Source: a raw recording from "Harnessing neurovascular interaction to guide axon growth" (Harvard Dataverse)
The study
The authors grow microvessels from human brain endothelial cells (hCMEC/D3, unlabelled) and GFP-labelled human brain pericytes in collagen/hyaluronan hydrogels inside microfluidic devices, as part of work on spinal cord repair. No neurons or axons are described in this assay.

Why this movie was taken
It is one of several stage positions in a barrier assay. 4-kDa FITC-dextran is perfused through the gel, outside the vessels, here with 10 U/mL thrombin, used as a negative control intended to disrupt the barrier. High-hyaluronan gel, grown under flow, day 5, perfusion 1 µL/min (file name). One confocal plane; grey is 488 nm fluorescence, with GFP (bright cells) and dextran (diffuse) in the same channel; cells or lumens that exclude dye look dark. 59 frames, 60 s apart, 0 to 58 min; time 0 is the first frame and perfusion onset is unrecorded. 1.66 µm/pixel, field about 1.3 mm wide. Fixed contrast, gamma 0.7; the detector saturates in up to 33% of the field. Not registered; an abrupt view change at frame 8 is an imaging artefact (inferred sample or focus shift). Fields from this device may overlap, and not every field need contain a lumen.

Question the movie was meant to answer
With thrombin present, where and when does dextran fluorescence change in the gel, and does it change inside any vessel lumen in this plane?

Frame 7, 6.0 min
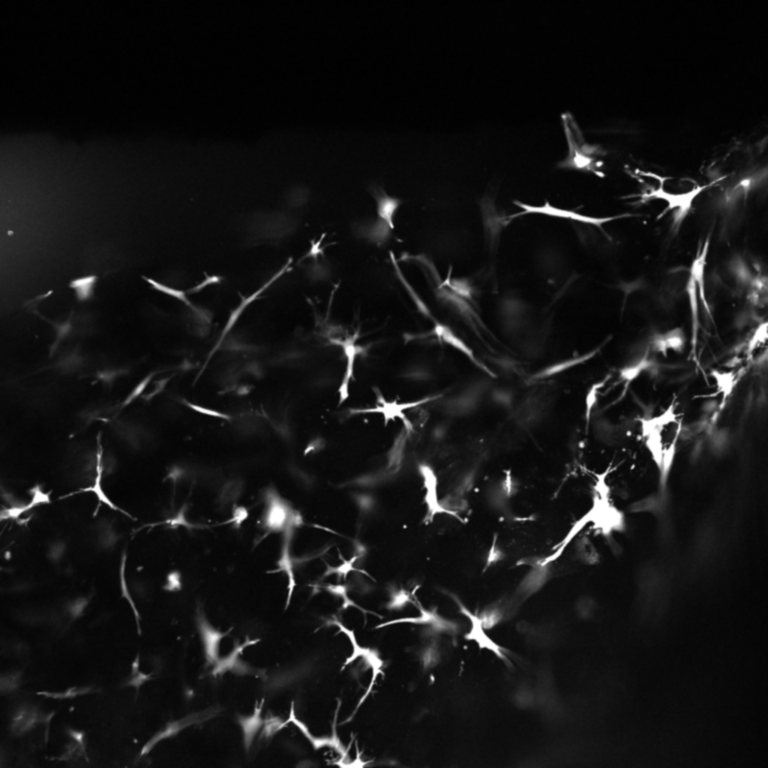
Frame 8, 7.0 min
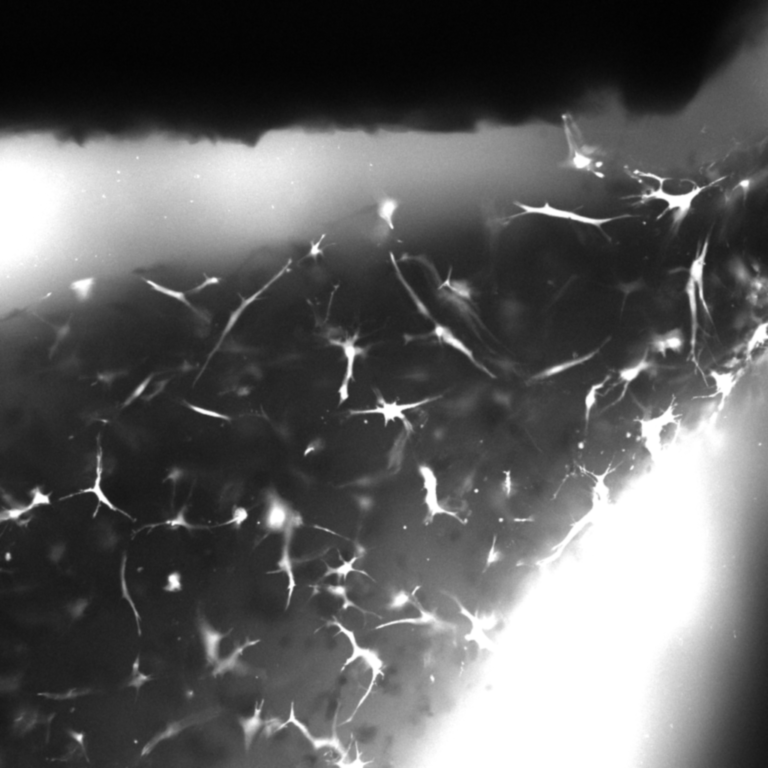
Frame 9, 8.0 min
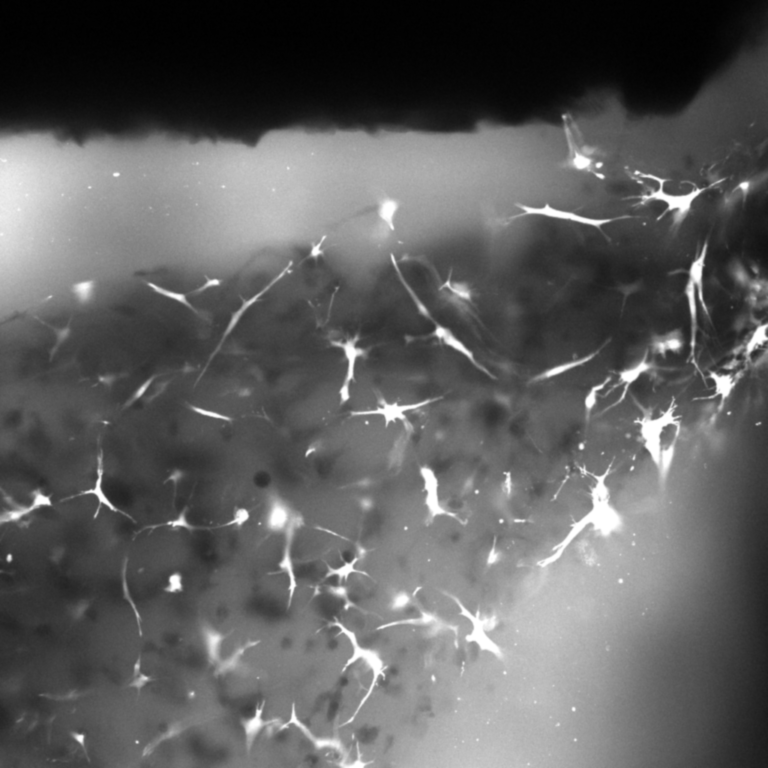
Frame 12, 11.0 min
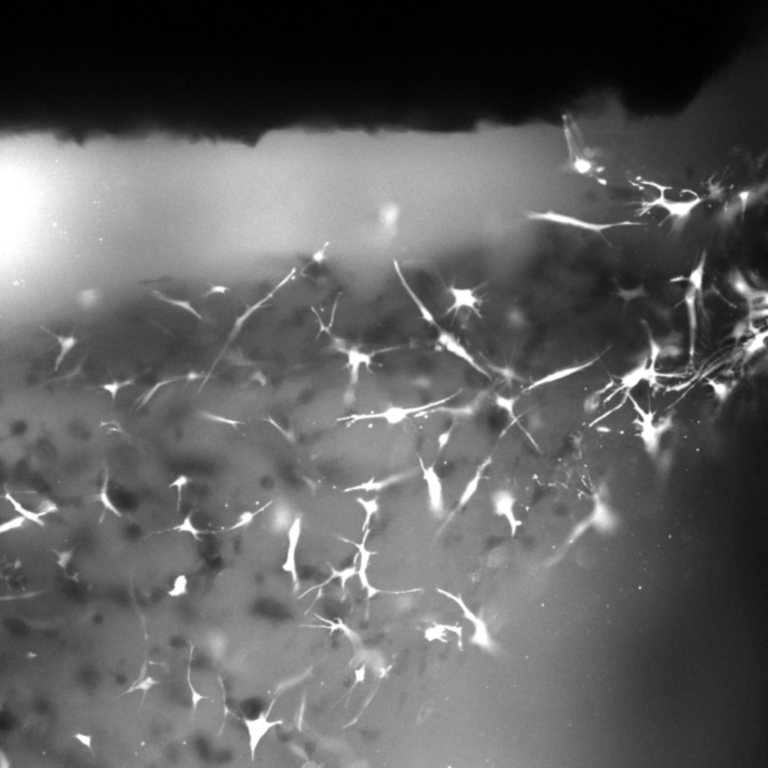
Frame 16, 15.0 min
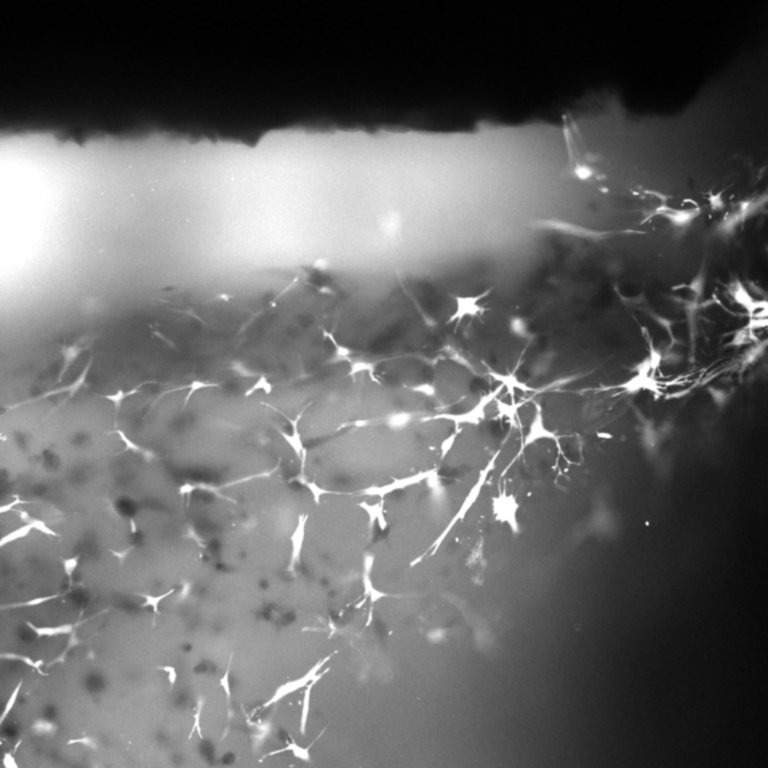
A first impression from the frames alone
Dextran is in the plane deep in the gel within about 1-2 min of the flood, too soon for diffusion from the visible face. Seen: the gel is nearly black at 6 min. At 8 min the far-left and lower-left gel is grey and holds crisp dark cell silhouettes, roughly 500-650 µm from the visible lower-right face (estimated from the sheets). Crisp silhouettes need dye around the cells near the focal plane; haze from other depths alone should not produce them. Established: free 4-kDa dextran diffuses only about 100-200 µm in 1-2 min. The gel beside the upper strip stays darker than this deeper gel, so that strip is a poor candidate source. Inference: interstitial flow, or dye film above or below the gel or entering from beyond the field, delivers tracer. If so, gel brightening here cannot be read as a diffusion or permeability rate, and thrombin may reach cells just as unevenly.

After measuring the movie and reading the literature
Dye reaches deep gel faster than diffusion allows
In one device, dye surrounds 9 of 10 dark cell shapes lying more than half a millimetre from any visible pool of dye within about two minutes of its arrival, too fast for diffusion from those pools; whether it was pumped through the gel, as the assay intends, or came from just above or below was not tested.

What cannot be tested comes first: with one plane, no flow-off run and no velocity, the route of the dye is inferred. What is seen is that it reaches deep gel fast.

The gel is dark until 6 min and the flood appears between 6 and 7 min. Pericytes move only 2-3 px by frame 9, so the change at frame 8 is mainly dye, not a new plane. Dark, dye-excluding bodies served as sensors, because haze from other depths brightens a body and its surroundings alike. Of 10 bodies more than 500 µm from visible dye, 1 stands out at 7 min and 9 at 8 min (median contrast 0.7, then 5.6). Choosing bodies at other frames gives 8 of 9, and shapes at random places give medians below zero. The reader's frame-8 grey is therefore mostly haze, but frame-9 tracer is real.

Diffusion from the visible faces fails. With D near 150 µm²/s (128-148 in water), concentration at 600 µm after 120 s is 0.16% of source; the far signal is about 43% of the near one. Saturation cannot cause this, as the ratio avoids saturated pixels. Display gamma was undone, no averaging or projection was involved, and cells drift too little by frame 9 to produce it. Smoothing and picking bodies by eye-catching contrast could bias sizes, which the random-place test guards against.

It repeats in field06 (22 of 26) and field01 (4 of 4), and partly in field04 (17 of 33, within its random-place range). These fields share one device. A low-hyaluronan static device, also with thrombin, filled slowly and evenly; it is unmatched and shows only that rapid filling is not universal.

The authors pump dextran through the bulk gel, so flow is the ordinary explanation, and tracer in this movie thins with distance from the lower-right face. Three results weaken it. Field01 shows no thinning with distance (17.0 far, 17.2 near). One-sided entry there vanished when bodies were chosen at frame 9 (p=0.77). The speed needed, 5-6 µm/s, exceeds the 3 µm/s culture value. A dye layer 100-150 µm above or below could do the same. I put flow at about 50% and an out-of-plane source at 38%.

The nearest paper, PMC7617951, already shows that about 1 µm/s flattens such gradients across 1.3 mm of collagen. What remains is a caution for this device: gel brightening is not a diffusion rate. The paper's permeability does not use it as one, and uneven thrombin exposure was not measured.

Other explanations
1. Dye film or sloping gel face above or below the plane (about 38%). FOR: with D=150, a film 100-150 µm away gives 0.26-0.60 of source in 1-2 min; field01 lacks a distance gradient; the gel edge shifts greatly as focus drifts; haze precedes silhouettes. AGAINST: graded arrival in the main movie, field06 and field04; far haze at frame 8 only about 15 against saturation at 255. Not excluded.
2. Dye-filled face just outside the left or bottom edge (about 7%). AGAINST: far-left tiles fill last in the main movie; field06, which appears to overlap, continues as gel.
3. Out-of-focus haze only (<3%): explains much of frame 8, not the growth of contrast to 5.6 and 9.3.
4. Focus or sample jump at frame 8 (<3%): cells persist (correlation 0.91) and contrast rises again in most tiles after the second flood.
5. Pure diffusion from visible faces (<2%): needs several hundred µm²/s or more.
6. Thrombin opening paths: untestable. The slow-filling, unmatched device also had thrombin.

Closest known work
Nearest: PMC7617951 (opened at passages): collagen I gel with controlled advective-diffusive gradients; for D about 130 µm²/s over 1.3 mm, profiles become almost flat above Péclet 10, about 1 µm/s. Same physics, length and D; differs in being a steady-state chemokine chip without vessels. Left as new: only a description of arrival in this one device.
PMC6379421 (source, opened): same assay; states interstitial perfusion; no report of where or when tracer arrives in the passages read.
PMC6172138 (opened at passages): 4-2000 kDa FITC-dextran diffusivity and hydraulic permeability in PEG gels; no vessels or arrival map.
PMC7295764 (opened at passages): 2 µm/s imposed flow in collagen with tumour spheroids; different question.
PMC3821608 (opened at passages): source of D for 3-4 kDa FITC-dextran only.
PMC6391837 (opened at passages): 2000-kDa tracer in hyaluronan; not directly usable.

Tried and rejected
- Grey level alone: mixes haze with in-plane dye; silhouettes used instead.
- Tile regression on the frame-11 pattern: same direction, but loses slope as cells drift; support only.
- One-sided entry: failed when bodies were picked at frame 9. A check also marked only part of the main movie's upper strip as dye; a check uses a lower threshold and supersedes it.
- Late inversion (gel brighter than the lower-right channel at frames 20-24): focus had shifted; not used.
- 'Strip gel stays dark, so the strip is no source': inconclusive.
- Absolute diffusion fit: channel saturated; internal ratio used.

